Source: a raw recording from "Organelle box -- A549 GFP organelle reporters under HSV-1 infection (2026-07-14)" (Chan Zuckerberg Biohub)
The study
Live A549 human lung adenocarcinoma cells, each well carrying one GFP-tagged organelle marker, are left uninfected or infected with mCherry-tagged herpes simplex virus 1 (HSV-1) at MOI 3 and imaged by spinning-disk confocal.

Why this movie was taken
It is one field of many, from infected well D5, in a collection comparing organelle markers with and without infection; it was not chosen for what it shows and may be uneventful. Uninfected fields with the same marker serve as controls. Top left: GFP-tagged PNPLA2, a lipid droplet marker, as a maximum projection that may not span the whole cell depth. Top right: label-free phase reconstructed from brightfield, one plane. Bottom left: the virus's mCherry, which fills infected cells, one plane. Bottom right: Hoechst (DNA), one plane. Six frames, at 0, 3, 6, 9, 12 and 15 h after virus was added; 0.351 µm per pixel. Cells can move, divide or detach unseen between frames. Fluorescence uses gamma 0.7 and fixed contrast; the brightest parts can saturate. Bleaching, drift and focus are not corrected.

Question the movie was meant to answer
Do the PNPLA2 signal, cell shape, nuclear DNA stain and viral mCherry change over 15 h after virus is added, and if so when and in which cells?

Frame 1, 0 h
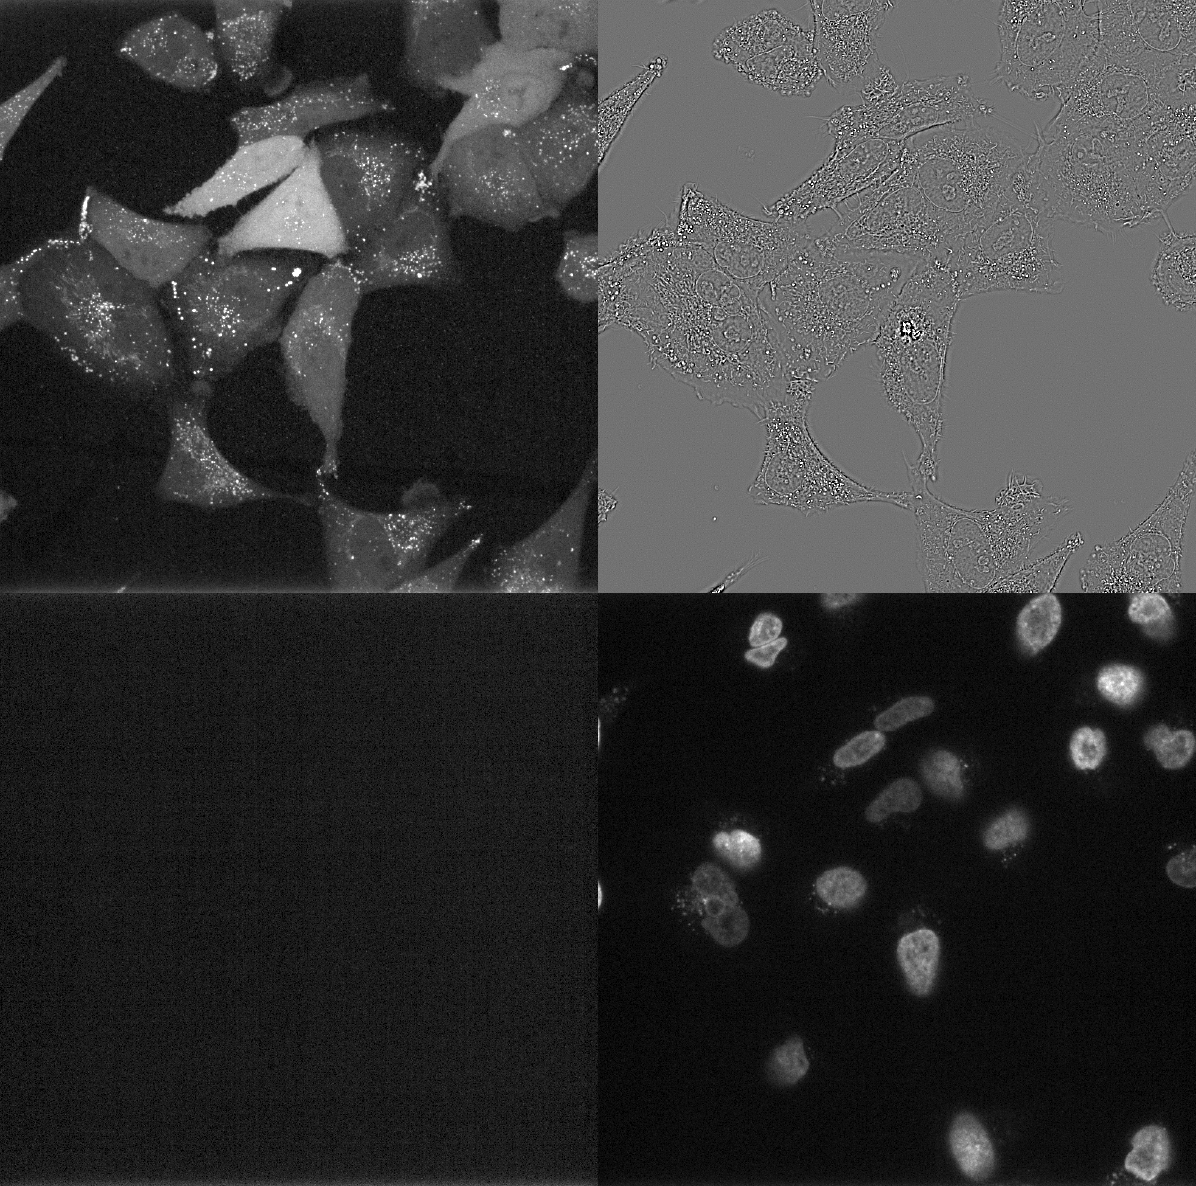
These A549 cells, from a lung tumour with alveolar type II-like features, store neutral fat in lipid droplets. PNPLA2 (also called ATGL) begins breaking that fat down by cutting a fatty acid from triglyceride at the droplet surface, supplying fuel and membrane building blocks. The enzyme exchanges between cytosol and droplets, and the cells show both pools here: a diffuse signal through the cytoplasm and many bright puncta, often clustered beside the nucleus, with some lined up along cell margins. Most puncta are probably droplets, though the marginal ones could be something else. Two adjacent cells are bright throughout with few distinct puncta, probably because they express more of the tagged protein and the cytosolic pool hides droplets.

HSV-1 delivers its DNA to the nucleus, expresses genes in waves and builds replication compartments that, in other work, push host chromatin aside. The experiment asks whether this also alters droplets and cell shape.

At 0 h the cells look uninfected: no viral mCherry is detectable, as expected before viral genes are expressed. The cells are spread, flat and in contact, with thin processes, and their nuclei have textured, interior-filling DNA. Some nuclei are already lobed or paired, so those shapes cannot later be credited to virus.

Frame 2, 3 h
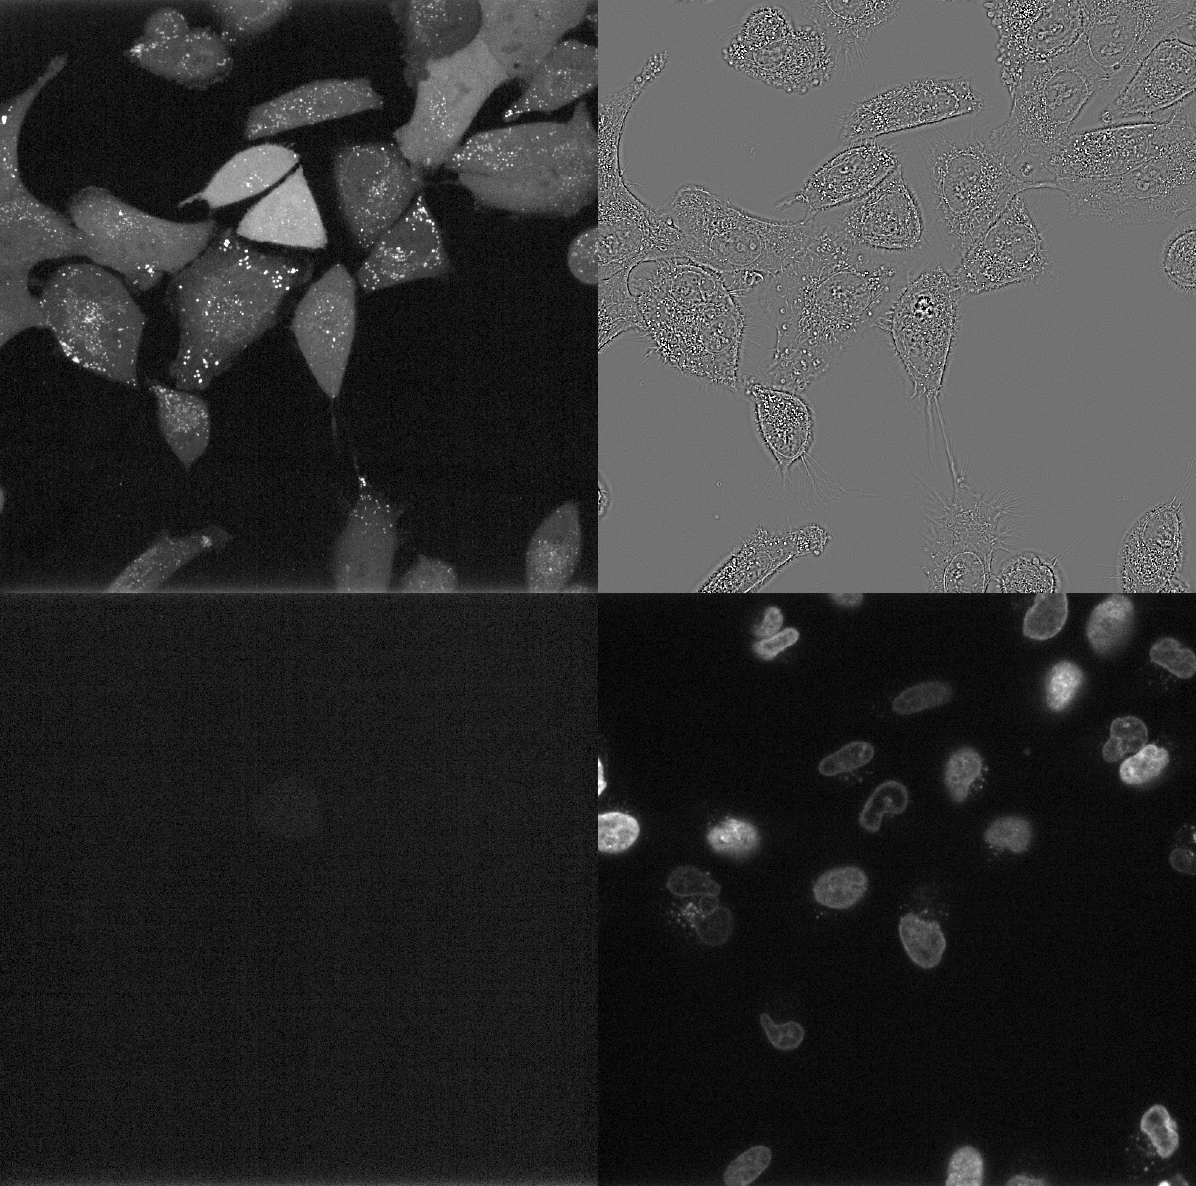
Many cells are pulling in their edges and losing contact, although viral mCherry is still almost absent. Gaps have opened around the central cells and cell cover has fallen from about 50% to 41% of the field. The small cell below them has withdrawn its long process and become compact, leaving thin retraction fibres, while the spindle cell stays tethered by fine strands. Uninfected cells with the same marker spread instead over these 3 h, so exposure to virus probably drives the retraction through the cytoskeleton and adhesion. A field from another infected well had not yet contracted, so differences between wells still matter.

Some nuclei now show DNA thinned inside and concentrated at the rim, clearest in the compact small cell, the bright triangular cell and the lobed pair. This fits viral compartments beginning to displace chromatin, though focus could contribute. Other nuclei remain textured. A barely detectable mCherry patch overlies the triangular cell, perhaps the first viral expression; its absence at 0 h argues against simple GFP bleed-through.

PNPLA2 puncta persist. In the central cell and one neighbour, they look larger or brighter toward the edges, suggesting droplet growth, clustering or more enzyme binding. The rows along margins have largely broken up as contacts opened.

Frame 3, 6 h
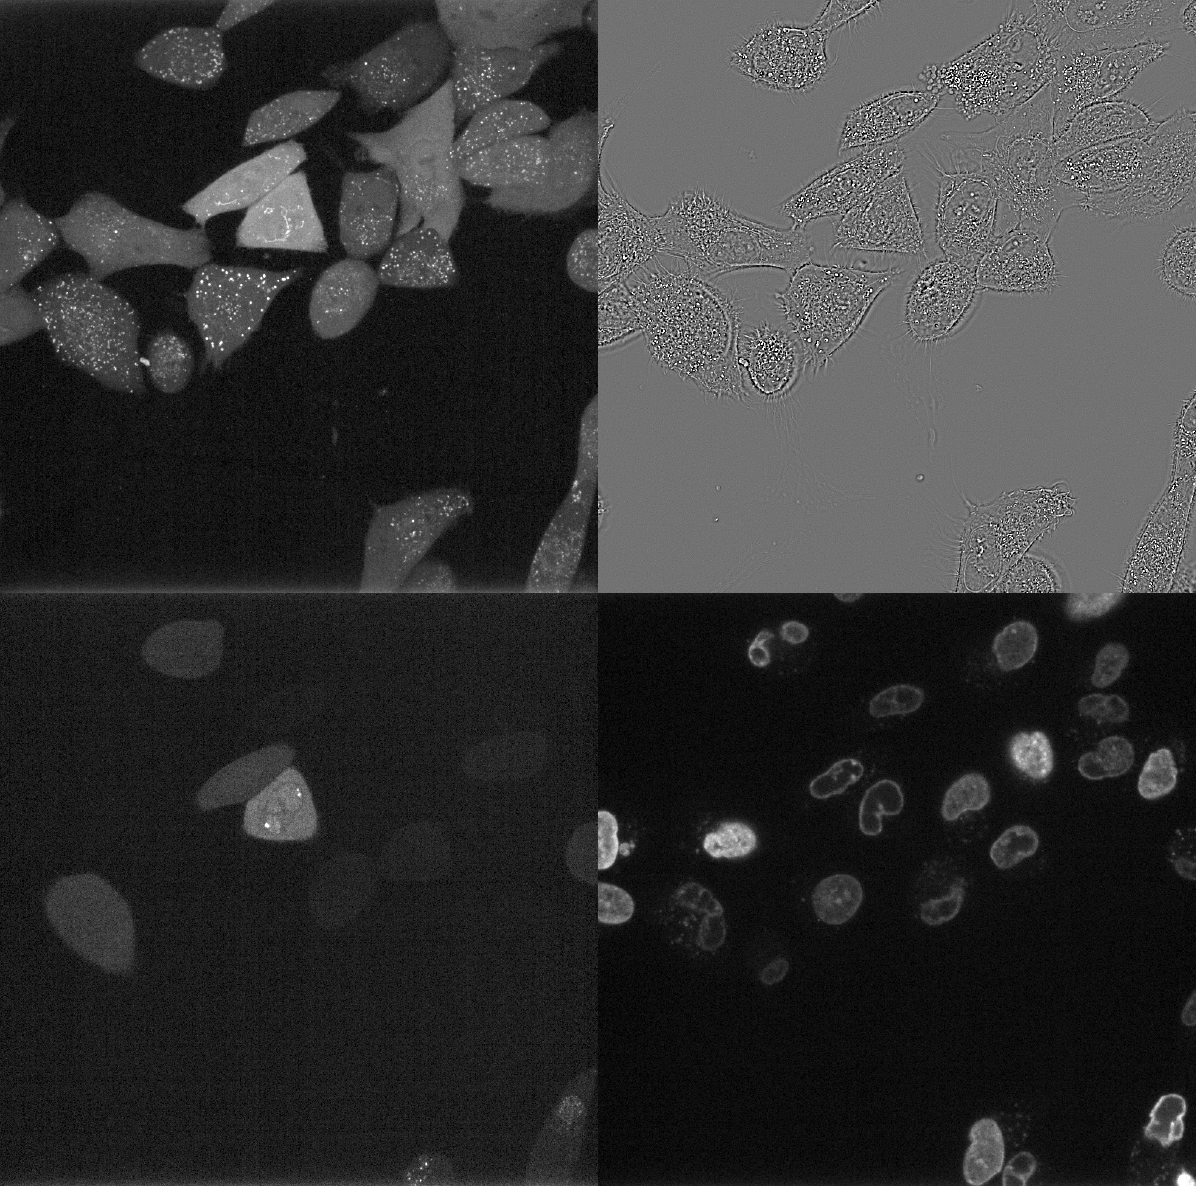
Viral gene expression is now clearly under way, but unevenly, as expected when cells receive different virus doses and start at different times. The triangular cell leads in mCherry and has bright spots near its nucleus; its equally PNPLA2-rich neighbour is much dimmer, so bleed-through cannot explain the signal. The large cell with the lobed nuclear pair is also positive, and several others are faint.

In these three cells the nuclei have cleared interiors and DNA at the rim or in strands between clearings, strengthening the case for growing replication compartments. The spindle cell has rounded, left its tether behind and gained faint mCherry and a hollowed nucleus.

PNPLA2 puncta in the large cell have scattered from clusters, probably through altered droplet transport or cell shape. The triangular cell gains a curved PNPLA2 line by its nucleus, perhaps remodelled membrane.

The central cell has contracted without detectable mCherry and keeps a textured nucleus, so its shrinkage and large puncta cannot yet be credited to virus.

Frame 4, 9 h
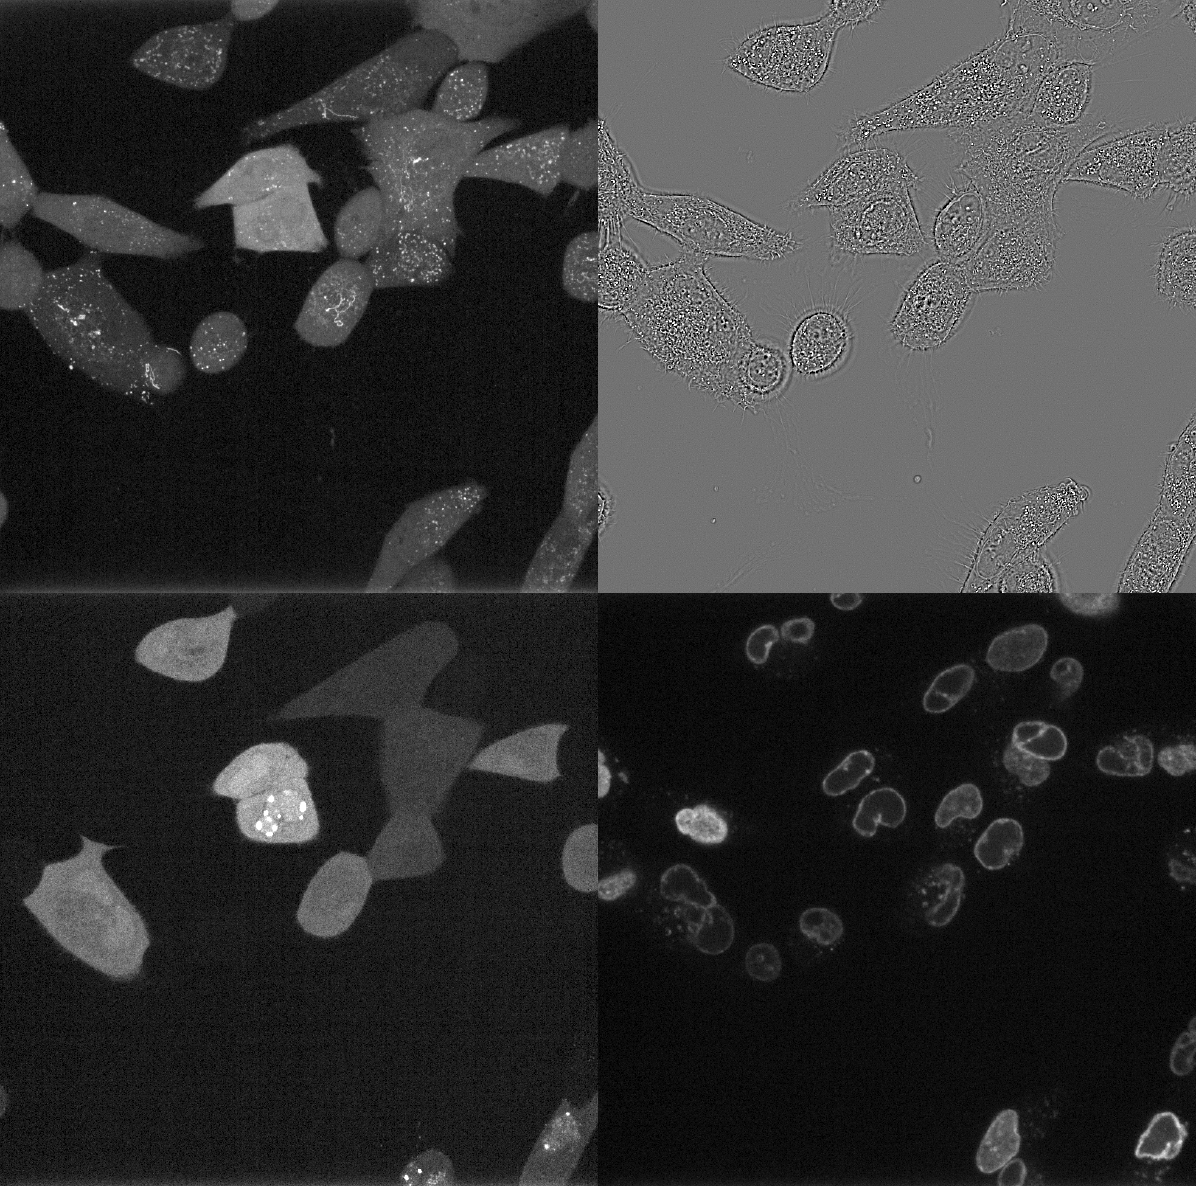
Infected cells are advancing through viral expression: mCherry rises strongly in the triangular cell's neighbour, the large cell and the rounded former spindle cell. The triangular cell's spots have grown and multiplied around the nucleus, probably where viral protein accumulates.

Some cells have probably fused. Two touching upper cells now look like one long cell with two nuclei, one hollow and one still textured, and the PNPLA2 difference between them has evened out. Nearly equal mCherry continues into the spread cell and its lower neighbour, as if cytoplasm were shared. HSV-1 glycoproteins can drive fusion, but overlap or unseen movement could mimic it.

PNPLA2 threads now curl through the former spindle cell and streak the spread cell, while the large cell's scattered puncta have regrouped. The triangular cell's curved line has gone, so this remodelling may be transient; aligned droplets or altered membranes could explain it.

The central cell has rounded up beside the small cell and kept many PNPLA2 puncta. Its nucleus has shrunk from about 260 to 180 µm² in section and is partly cleared, but it has no clear mCherry, so early infection is possible but unproven. A second mCherry-negative cell, between the triangular cell and the upper group, has rounded too, with a mostly textured nucleus.

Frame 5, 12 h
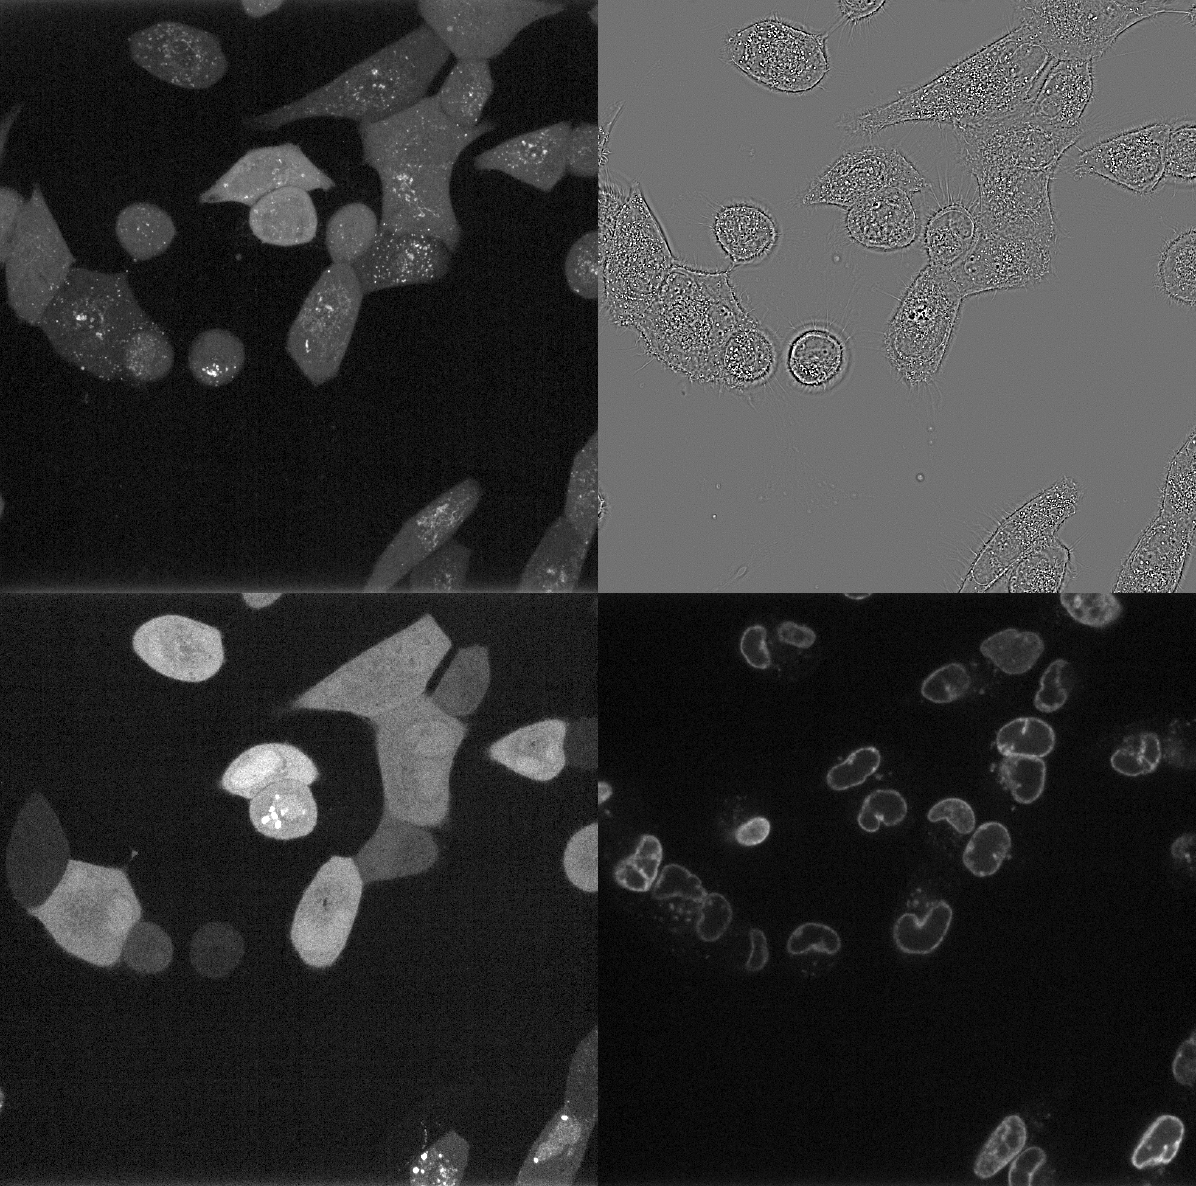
Viral expression is still climbing and reaching later cells. The long upper cell and the spread cell brighten strongly together in mCherry, but the touching lower neighbour stays dim. This argues against the three-way cytoplasm sharing I suggested at 9 h, although the upper two could still be joined. mCherry is concentrating further over some nuclei, to about 1.5 times the cytoplasm in the triangular cell's neighbour, perhaps because protein enters and is retained there.

The compact small cell beside the large cell turns faintly positive, hours after its DNA moved to the rim. The rounded central cell does so too, and its nucleus, only partly cleared at 9 h, is now a hollow crescent. Both support nuclear remodelling preceding detectable mCherry, and they make infection of the central cell likely. The rounded cell next to the triangular cell is still negative, its nucleus indented but not hollow. Another rounded, negative cell at the left has a dense nucleus that has shrunk by nearly half since 9 h, so it is possibly stressed or dying.

PNPLA2 threads shorten in the re-elongated former spindle cell, and in the central cell fewer puncta remain, gathered to one side. A lower cell with barely any mCherry exchanges puncta for a network, so reorganisation does not track mCherry alone.

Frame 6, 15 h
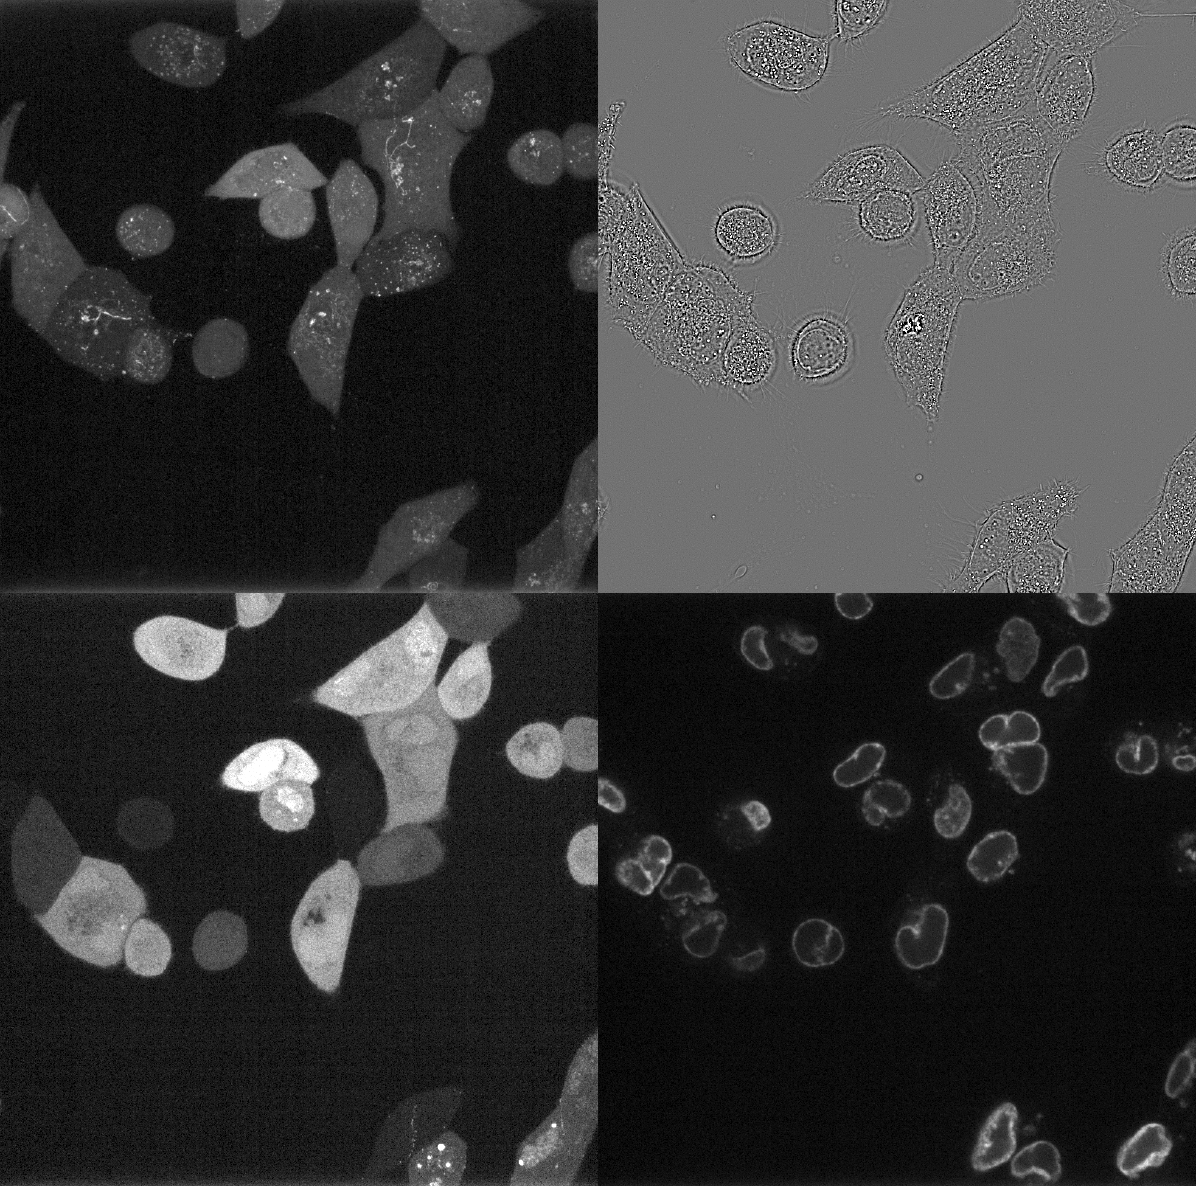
Viral expression is entering its later adopters while leading cells keep accumulating mCherry. The small cell beside the long upper cell and the one touching the large cell go from dim to bright, the rounded central cell gains more, and the rounded cell with the dense nucleus turns faintly positive. The long upper cell now far outshines the spread cell across a sharp border, arguing against the shared cytoplasm I suggested between them. Within the long cell, mCherry is as enriched over the textured nucleus as over the hollow one, so hollowing alone does not explain nuclear enrichment. In the originally triangular cell, most spots give way to a patch over the nucleus, perhaps protein redistributing.

The cell beside the triangular cell has re-spread, so its rounding was reversible. Its nucleus stays textured while very faint mCherry appears, probably early expression.

PNPLA2 threads lengthen in the spread and large cells, reaching about 27 µm in the large one, perhaps on remodelled membrane or aligned droplets. The central cell, still round and with a hollow nucleus, loses nearly all its puncta but keeps diffuse signal, so droplets may have been consumed or released the enzyme, though sampling depth could contribute. The lower cell's network fades as faint mCherry appears, so its reorganisation preceded detectable expression.

